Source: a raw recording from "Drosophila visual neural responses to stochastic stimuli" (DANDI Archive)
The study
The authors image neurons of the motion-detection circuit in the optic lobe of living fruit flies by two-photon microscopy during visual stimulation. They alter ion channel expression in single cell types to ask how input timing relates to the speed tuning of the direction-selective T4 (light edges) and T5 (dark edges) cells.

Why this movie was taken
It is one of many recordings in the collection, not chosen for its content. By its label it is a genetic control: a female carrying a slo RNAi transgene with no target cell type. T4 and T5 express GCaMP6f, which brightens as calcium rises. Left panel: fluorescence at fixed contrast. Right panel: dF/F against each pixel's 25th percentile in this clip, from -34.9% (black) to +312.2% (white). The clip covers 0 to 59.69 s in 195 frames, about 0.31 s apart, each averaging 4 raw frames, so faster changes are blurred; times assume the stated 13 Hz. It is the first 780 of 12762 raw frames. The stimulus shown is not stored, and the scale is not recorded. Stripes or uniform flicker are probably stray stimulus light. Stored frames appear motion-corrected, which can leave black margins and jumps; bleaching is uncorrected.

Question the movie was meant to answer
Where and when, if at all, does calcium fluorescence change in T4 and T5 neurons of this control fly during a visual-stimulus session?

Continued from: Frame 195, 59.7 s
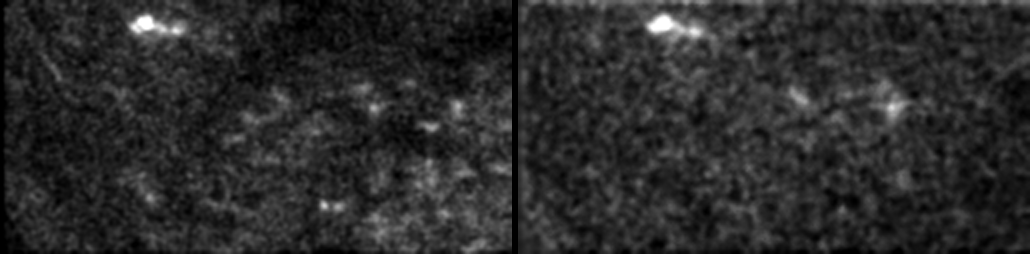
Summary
T4 and T5 neurites compare inputs from neighbouring points in visual space; from other work, this makes them prefer one direction of motion, T4 for brightness increments and T5 for decrements (PMC5582866). When driven, they admit calcium, which GCaMP6f reports. Over this minute, the cells alternated between quiet and brief travelling activity. A few bright spots fell toward baseline by 7.7 s, probably through bleaching, focal drift or waning calcium. Ordered sweeps then began at about 10.5, 22.2, 34.2, 46.2 and 58.5 s, nearly 12 s apart. In each, calcium rose in some neurites and faded within a few hundred milliseconds as neighbours lit up, often along two paths at once. The first, second and fifth crossed the field one way, the third and fourth the opposite way. The first four lasted two to three seconds, with quiet between; the fifth was still active at 59.7 s. A field-wide background rose with the first, third and fifth sweeps, stayed high, and fell around the second and fourth. It changed by similar amounts in dark gaps and labelled tissue, so it is probably stray display light. The likeliest account is alternating light and dark edges crossing retinotopic arbors, two one way and then two the other, although no stimulus record confirms it.

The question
The movie answers it largely for when and where. Calcium fluorescence changes in five sweeps, clearest at 10.5 to 12.0, 22.2 to 24.6, 34.2 to 36.0, 46.2 to 48.3 and 58.5 to 59.7 s, in beaded neurites, fibres and compact patches outside the dense tissue, as at 11.7, 47.4 and 59.7 s. Near-stationary persistent spots make movement an unlikely cause. In three other flies of the collection the background follows nearly the same time course, and in the two whose sweeps could be followed their direction reverses at the same point, so the timing belongs to the stimulus session and not to this fly. The background suggests mainly T4 in the first, third and fifth sweeps and mainly T5 in the second and fourth, but the labelled cells are not separated. The neuropil and layer remain unknown. Individual cells' direction and speed tuning is untested, and one control clip cannot reveal any effect of slo.

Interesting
First, direction and background together look like a four-condition cycle of about 48 s, and the fifth sweep repeats the first more closely than any other pair matches. Fairly sure of the pattern, moderately sure of the edge polarity. Test: align the remaining raw frames to the stimulus log and check whether every fourth response matches.

Second, the two-lobed edge patch is strong at 11.7, 34.8 and 59.7 s, whenever the background rises, and flat in the second and fourth sweeps, although the third ran the opposite way. It may hold T4 neurites of more than one direction subtype, while the curved fibre, strong only in the fourth sweep (47.4 to 48.0 s), may be a T5 axon. Fairly unsure. Test: present each direction and edge polarity repeatedly, with T4 and T5 labelled separately.

Third, the persistent spots do not follow the sweeps and lose at least 40% of their fluorescence above background by 59.7 s, while the dense tissue loses about a quarter. They could be autofluorescent, sensor-rich but silent, bleaching or drifting out of focus. Lack of sweep-locked change is fairly sure; identity is not. Test: image siblings without GCaMP, and depolarise with potassium.

